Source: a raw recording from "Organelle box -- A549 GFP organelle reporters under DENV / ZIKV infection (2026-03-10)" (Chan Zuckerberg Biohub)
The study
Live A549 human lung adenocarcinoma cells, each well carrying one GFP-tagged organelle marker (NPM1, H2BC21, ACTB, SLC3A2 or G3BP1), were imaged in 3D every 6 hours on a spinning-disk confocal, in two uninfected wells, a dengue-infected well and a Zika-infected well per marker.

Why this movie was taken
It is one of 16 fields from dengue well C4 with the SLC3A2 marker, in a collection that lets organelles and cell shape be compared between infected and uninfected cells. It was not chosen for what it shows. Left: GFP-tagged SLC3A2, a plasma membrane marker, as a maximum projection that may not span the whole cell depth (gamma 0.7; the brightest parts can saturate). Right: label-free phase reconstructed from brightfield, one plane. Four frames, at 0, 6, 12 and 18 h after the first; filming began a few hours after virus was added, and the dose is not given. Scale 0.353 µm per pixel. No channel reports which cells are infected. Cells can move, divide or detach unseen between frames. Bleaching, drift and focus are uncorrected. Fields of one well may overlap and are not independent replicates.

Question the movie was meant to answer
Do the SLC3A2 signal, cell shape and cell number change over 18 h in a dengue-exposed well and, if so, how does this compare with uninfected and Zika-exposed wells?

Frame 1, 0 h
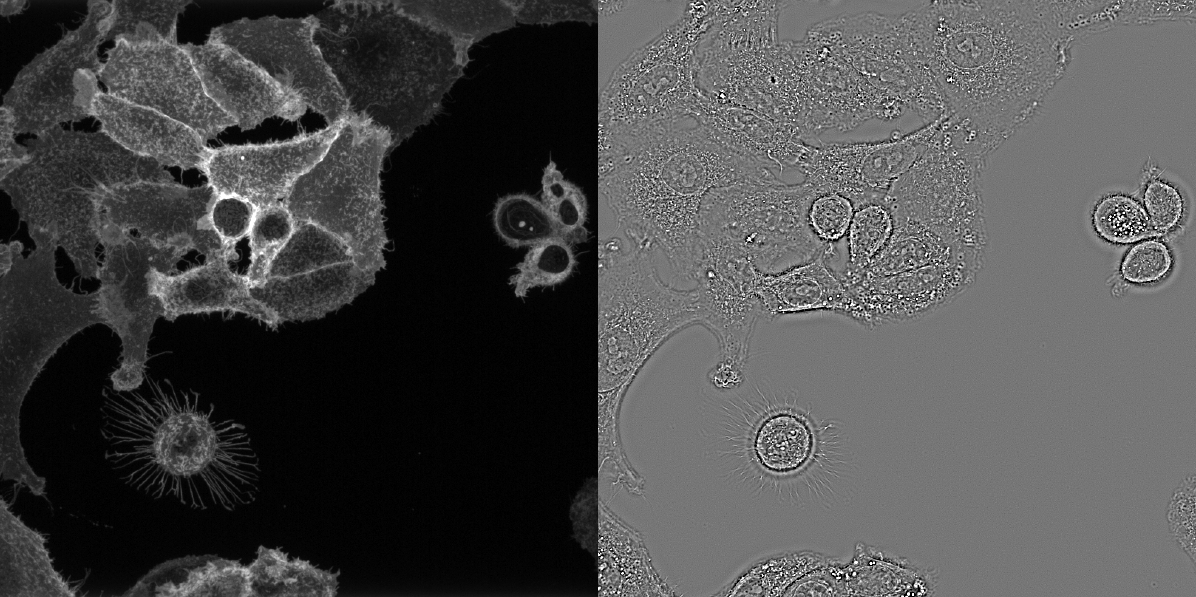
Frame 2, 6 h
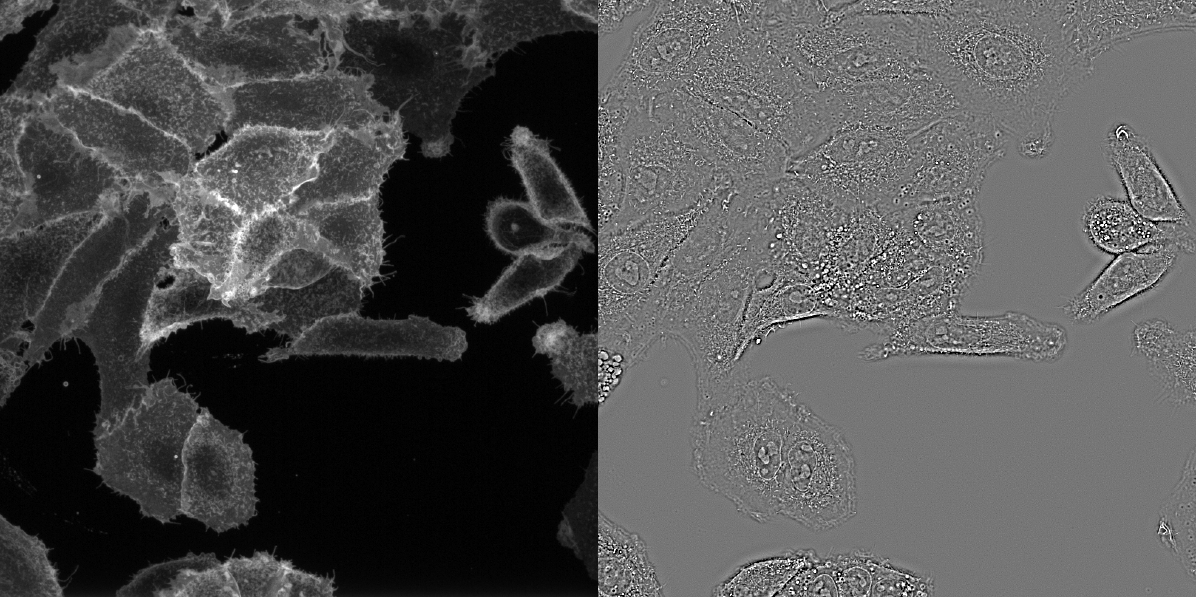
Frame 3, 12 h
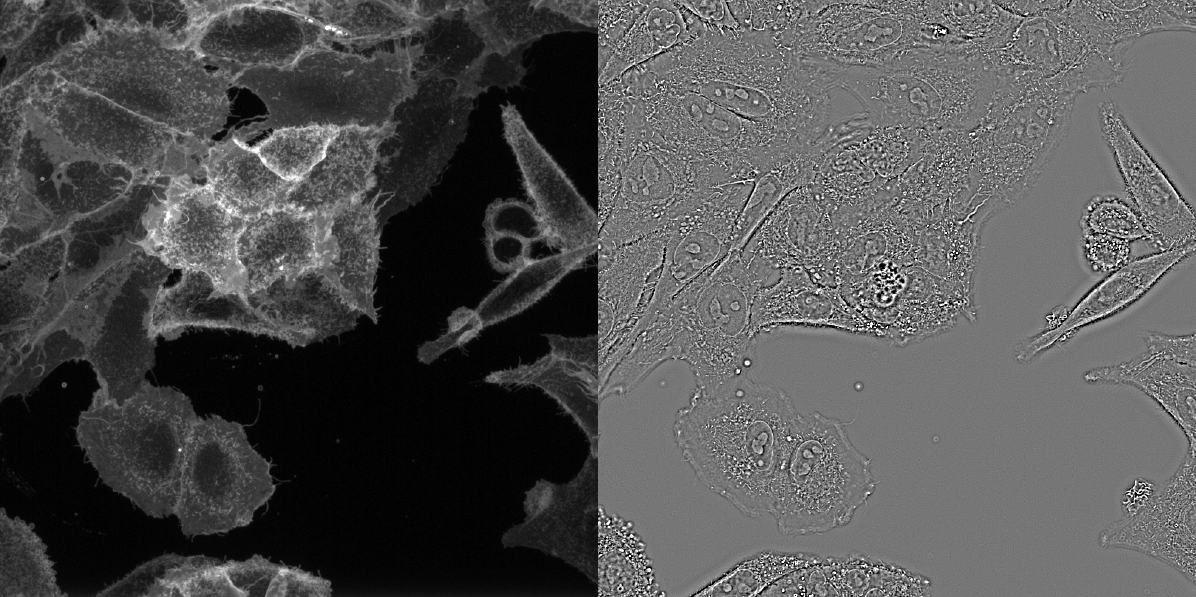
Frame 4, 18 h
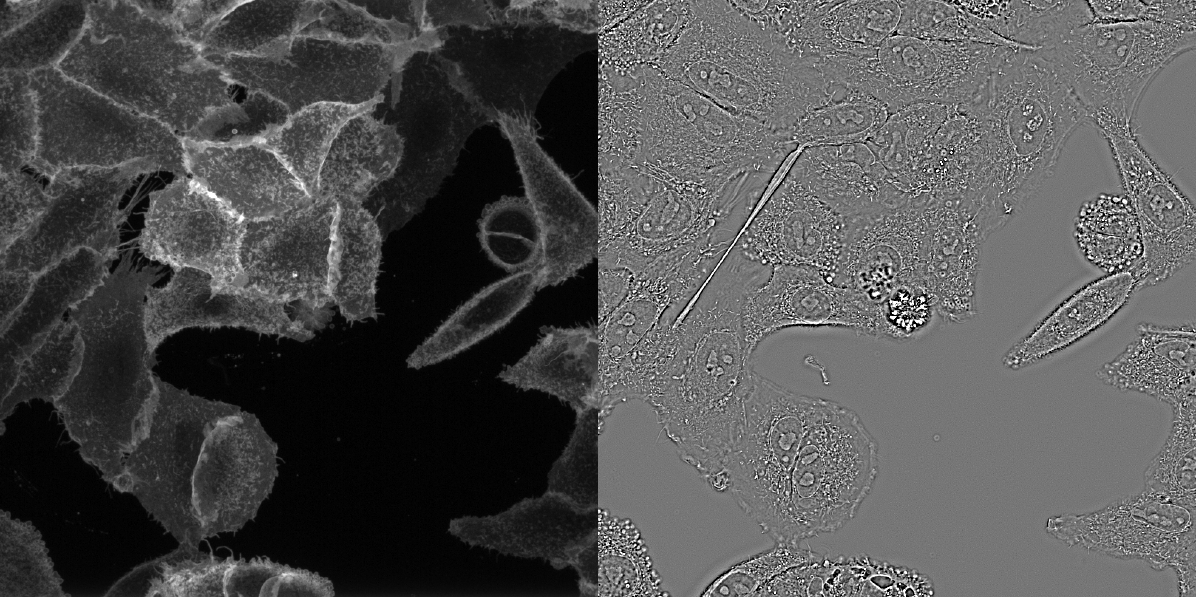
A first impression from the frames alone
SLC3A2 dims while phase granules rise in infected-well fields but not in uninfected ones. From the notes' measurements: mean SLC3A2 fell about 15% from 6 to 18 h here, 16% in another dengue field and 11% in one Zika field, while three uninfected fields rose 2 to 4%; phase granule density split the same way. Inference: a shared flavivirus response (reduced synthesis, internalisation, altered membrane or lipid stores) or changed cell height could couple them. Only one dengue and one Zika well are involved, so a well effect remains possible.

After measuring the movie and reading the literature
Membrane marker stops rising in virus-exposed wells
From 6 to 18 h a cell-surface protein tag stayed flat in total and thinned per area in 4 of 4 fields from one dengue and one Zika well while its total grew in 2 of 2 uninfected fields; the matching granule rise is mostly a change in image contrast, and infection is not shown to be the cause.

What is missing comes first: nothing here marks infected cells, each virus has one well, and neither full-depth signal nor a reliable cell count is available. The cause is therefore untested.

The first reader said that SLC3A2 dims and phase granules rise in exposed fields but not in uninfected ones. I re-measured the main field and five others, from one dengue, one Zika and two uninfected wells.

The dimming is there. From 6 to 18 h, mean signal over covered area falls in 4 of 4 exposed fields (15, 15, 12 and 5%) and rises 5-7% in 2 of 2 uninfected fields. Resampling excludes no change in 3 of the 4. From 0 h it is weaker: 1 of 4 does so, and the main field loses only 5%. Bleaching and saturation are unlikely. The projection could contribute, because a flatter cell shows less folded membrane per pixel.

Total signal separates the fields better: from 6 to 18 h it is flat in 4 of 4 exposed fields (0.93-1.02) and rises 36% and 41% in the uninfected ones. Two facts limit this. Most of the gap is that uninfected fields gained more covered area, through growth, spreading or cells moving in. And from 0 to 6 h the exposed totals rose by 10-34%, at least as much as the uninfected. Hand-followed groups are mixed: of four usable exposed groups one is flat, one falls and two rise; both uninfected groups rise. A count of GFP puncta gives no sign of internalisation, though that counter was not validated.

The granule claim does not stand as stated. Raw counts split in the reported direction in 6 of 6 fields, but neither dengue rise is clear from 0 h. A 10% contrast loss removes about a fifth of the peaks, and a threshold scaled to each frame's texture removes the split. Thickness or focal plane would act this way; one uninfected field shows double edge fringes. Normalisation could also hide a true rise. Places that dim are not those that gain granules, in 6 of 6 fields.

Dengue and Zika repress host translation, dengue also in A549 (PMC5225315), which could stall a host reporter; hepatitis C virus raises SLC3A2 instead (PMC6195511). There is no source paper, and searches found no report of SLC3A2 loss under dengue or Zika. I put a virus-linked stall at about 40% and a well or field effect at about 35%. Full-depth signal per counted cell, replicate wells and an infection stain would decide; the other GFP markers would test specificity.

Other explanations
Well, plating or field-composition effect (growth, density, cells moving in), about 35%: one well per virus; area gain differs between exposed and uninfected; ZIKV_13 starts at 108 against 149-175 in the other five. Against: four wells, with the two uninfected agreeing.
Cell height or projection geometry, about 15%: flatter cells put less folded membrane under each pixel. Against as sole cause: uninfected cells gained more area without dimming.
Internalisation or degradation, about 5%: GFP puncta density does not rise 6-18 h in the way this predicts (DENV_11 49 to 51, DENV_7 55 to 54, ZIKV_13 66 to 57, ZIKV_3 58 to 53 per 10,000 px). This counter was not checked against known puncta and also picks up surface texture, so it is weak evidence.
Bleaching, gain, saturation, black point, about 5%: uninfected fields do not dim, saturated pixels under 0.1%, background near zero; well-specific illumination is not excluded.
Granules, focal plane or thickness: contrast shifts by broadly similar factors at all scales in uninfected2_9 and DENV_11, uninfected2_9 has double edge fringes, normalisation removes the split. Caveat: granules contribute to texture SD, so normalising can hide a true rise; a lipid-droplet rise is not excluded.

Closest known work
Nearest: PMC5225315 (opened passages): DENV and ZIKV repress host translation in Huh7, DENV also in A549, mostly 18-36 h p.i. at MOI 10. Same: viruses, A549 for DENV, predicts a stalled host reporter. Differs: no SLC3A2, no live imaging. Left as new: only the live SLC3A2 plateau, in one well per virus.
PMC6195511 (opened passages): hepatitis C virus raises SLC3A2 over days in Huh7.5; same protein, opposite direction.
PMC3966871 (opened passages): SILAC of DENV-2 A549 nuclear and cytoplasmic fractions at 28 h p.i.; the search for SLC3A2, 4F2, CD98 returned no passage naming them; supplementary tables not seen.
PMC12621716 (opened, abstract only available): cholesteryl-ester droplets increase early in flavivirus infection; possible granule parallel.
PMC9667116 (not opened, search abstract): ZIKV lipophagy shrinks droplets in Huh7, opposite direction.

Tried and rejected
First granule masks filled enclosed background in uninfected1_5 at 12 and 18 h and exaggerated its fall (8.5 to 5.1); corrected in a check (8.6 to 6.2). The tile GFP intervals in a check shared that mask and are not used. The edge-profile focus metric was too noisy. Excluding rounded cells and debris kept the raw granule direction, but normalisation removed it. Automatic islands were mostly not intact. In a check the ZIKV_3 group (2.97 to 2.36) is withdrawn: the picture in a check shows the 18 h window leaving out cells that may belong to it. Cell counts by eye from checks were not reliable enough to report. An unrequested sixth folder (other8) was present in the sandbox; one first-frame mean was printed and it was not used, its identity not being given.

